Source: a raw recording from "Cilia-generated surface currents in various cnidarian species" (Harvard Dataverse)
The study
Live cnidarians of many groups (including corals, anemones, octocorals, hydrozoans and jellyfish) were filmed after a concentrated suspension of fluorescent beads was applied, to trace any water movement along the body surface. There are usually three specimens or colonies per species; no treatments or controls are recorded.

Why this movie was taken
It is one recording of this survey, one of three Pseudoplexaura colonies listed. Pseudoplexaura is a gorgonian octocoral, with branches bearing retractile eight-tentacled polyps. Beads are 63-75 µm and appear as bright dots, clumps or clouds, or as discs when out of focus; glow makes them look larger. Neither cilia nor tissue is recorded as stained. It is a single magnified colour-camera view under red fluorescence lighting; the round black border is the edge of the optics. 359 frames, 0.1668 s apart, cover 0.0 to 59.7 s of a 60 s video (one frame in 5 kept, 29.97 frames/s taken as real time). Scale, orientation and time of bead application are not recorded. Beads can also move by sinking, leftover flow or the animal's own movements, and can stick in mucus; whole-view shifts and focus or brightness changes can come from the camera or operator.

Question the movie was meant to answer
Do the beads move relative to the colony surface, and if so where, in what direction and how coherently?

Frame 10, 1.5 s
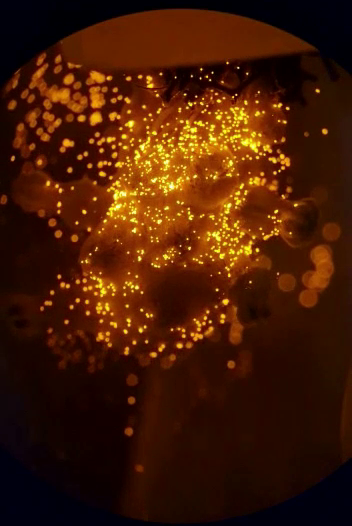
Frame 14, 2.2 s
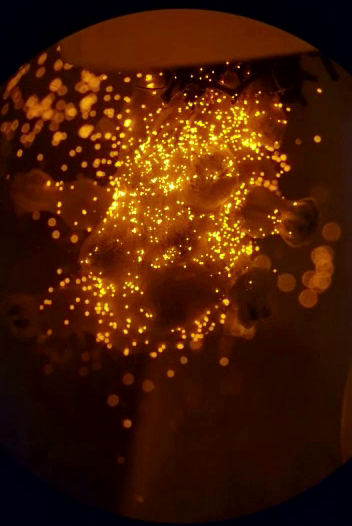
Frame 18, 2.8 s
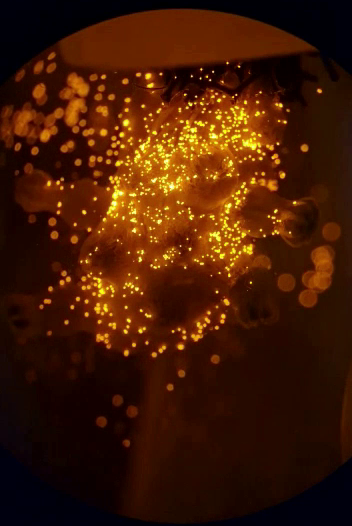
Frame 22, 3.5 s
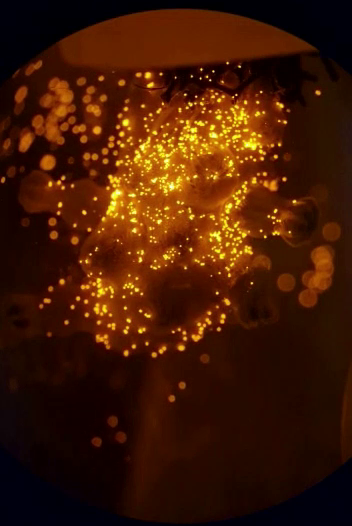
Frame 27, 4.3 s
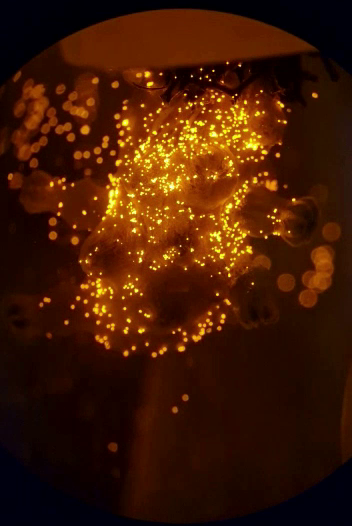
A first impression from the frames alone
Loose beads move outward over the tissue in all directions, at steady pace, while their number falls. Seen: about a third of the tissue beads move between 1.5 and 4.3 s, about 95% of them toward the nearest margin (left, right, down, and a few toward the mount), in step with neighbours. The moving share falls to about one in six by 17-25 s and about one in twenty by 40-47 s, with little change in speed, while most central beads stay put. Inference: flanks that diverge rule out one passing current, and a steady pace argues against fading leftover flow. A constant drive emptying a limited supply fits: cilia, a slipping mucus sheet, or settling down a dome seen from above. Whether octocoral coenenchyme moves water or particles by cilia is poorly known, so this is the movie's main candidate for surface cleaning.

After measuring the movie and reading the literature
Beads slide off a soft coral, probably passively
In one soft-coral colony, plastic beads slid outward over the tissue until most of the moving ones were stuck or lost from view; the study's paper finds no surface cilia in this coral, so passive downhill sliding is the likeliest, but untested, cause.

On this one gorgonian colony, beads do slide outward over the living tissue. After registration, which shows one early bump and then a steady view, 196 of 437 tracked tissue beads moved in the first usable window. In a recount, 178-184 of 197 movers headed outward for any of five centres, and all 26 blocks with at least three movers had an outward majority; shuffling gave about half. The moving share fell to 14% by 17 s and 2% by 55 s.

Parts of the first description need narrowing. Speed is not quite constant: 18 of 24 matched cells are slower later, and with a lower cutoff the median falls from 1.06 to 0.65 px/s. Inner tissue is less mobile, not still. The load is only partly shed: 468 detected beads become 290.

The cause is untested, since no dead colony, cast, tilt or focal stack exists. Cilia are very unlikely: the source paper, found after the main measurements, names Pseudoplexaura among octocorals without surface currents and reports no extending surface cilia, with two stony corals as positive controls. Beads were dropped from a few millimetres above into shallow water under a stereomicroscope, so gravity probably runs along the view.

Passive sliding down a rounded branch fits best. Movers blur as they travel in 106 of 147 tracks, against 43 of 84 static beads, so they change depth. Stuck beads lie among moving ones. Of 195 long tracks, 64 stop and 3 start; 49 could not be classed, and only 10 of the 75 that kept moving were followed past the tissue edge. Lodging is seen; exit is mostly inferred.

Several results count against certainty. Static beads do not show the sharp centre that a dome in focus predicts. Speed is flat with distance from the margin. Most upper movers, 27 of 39, go toward the mount. Free beads off the left flank drift at 9-17 px/s almost to the end, so lasting water motion may help. One clump seems to leave as a blob, perhaps in mucus. A single projected view can turn descent into apparent outward travel.

Two other colonies were opened. Neither shows strong motion, but both excerpts start at least 37 s into their videos, so the early phase is unreplicated.

Passive shedding by gravity and colony shape is already described for stony corals. What is left is a measured case in one colony, and a caution that outward, aligned bead tracks alone do not prove cilia.

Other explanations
1. Water motion alone (leftover or convective), about 12%. For: the lasting off-left stream and the mild slowing on tissue (18 of 24 cells). Against: a single passing current cannot drive opposite flanks; stuck beads sit beside movers. A divergent convection cell is not excluded.

2. Mucus sheet slipping, about 10%, or a local contributor. For: neighbour cosine 0.93 and neighbour speed correlation 0.57; one bright clump on the left margin seems to leave as a blob at about 10-16 s (by eye, one event, not tracked). Against: still and moving beads interleave, beads stop one by one. Without cilia the sheet would itself need gravity or flow, so it overlaps the best explanation. Mucus is not visible or stained.

3. Cilia, about 2%. For: outward, locally aligned motion. Against: the paper's anti-tubulin staining reports an unciliated Pseudoplexaura surface, with two hexacorals as positive controls. That staining is on other, fixed material, not this colony.

4. Camera, <1%. View steady after frame 9; median late track speed 0.04 px/s.

5. Projection and excerpting. The single projected view could make descent down a side look like outward travel; that is part of the best explanation. One frame in 5 is not a concern on tissue (1 px/s is about 0.17 px per frame). Tracker loss in dense areas and the speed cutoff affect counts and the 'steady pace', not direction.

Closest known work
Nearest: PMC13111671 (opened in passages), same dataset and genus. Same: bead tracing on Pseudoplexaura. It reports no surface current and no surface cilia. Left as new: the measured outward, partial, roughly half-minute shedding in one colony.

PMC8795188 (opened in passages): stony coral Stylophora; passive shedding by colony morphology, turbulence and gravity, branching form aiding particles to fall off, and mucus strands. Same proposed process; differs in species; no per-particle tracking in the passages read.

PMC5457406 (opened in passages): passive forces of gravity and flow work with active cleaning in corals. General statement only.

PMC7200650 and PMC13319206 (search results only, not opened): ciliary flows in Porites and black corals; a different mechanism.

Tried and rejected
Camera drift or bump: rejected. One passing current: rejected by opposing flanks, shuffle and block counts (12, 14, 30). Choice of centre and cutoff: outward result holds for all of them. Constant speed: not upheld (18 of 24 cells slower; falling median at cutoff 0.3). Dome shape from blur: movers agree (16), static beads do not (31). Speed against distance from the margin: flat, not decisive (14). Blur of free beads: left stream unchanged, below the tip sharpens (n=5), right blurs (n=4) (16), so depth sign stays open. Brightness of movers against still beads: no difference, 39.1 against 39.5 (16). Moving beads in whole-field counts of the other colonies: mostly off tissue (13), removed by tissue masks (21).

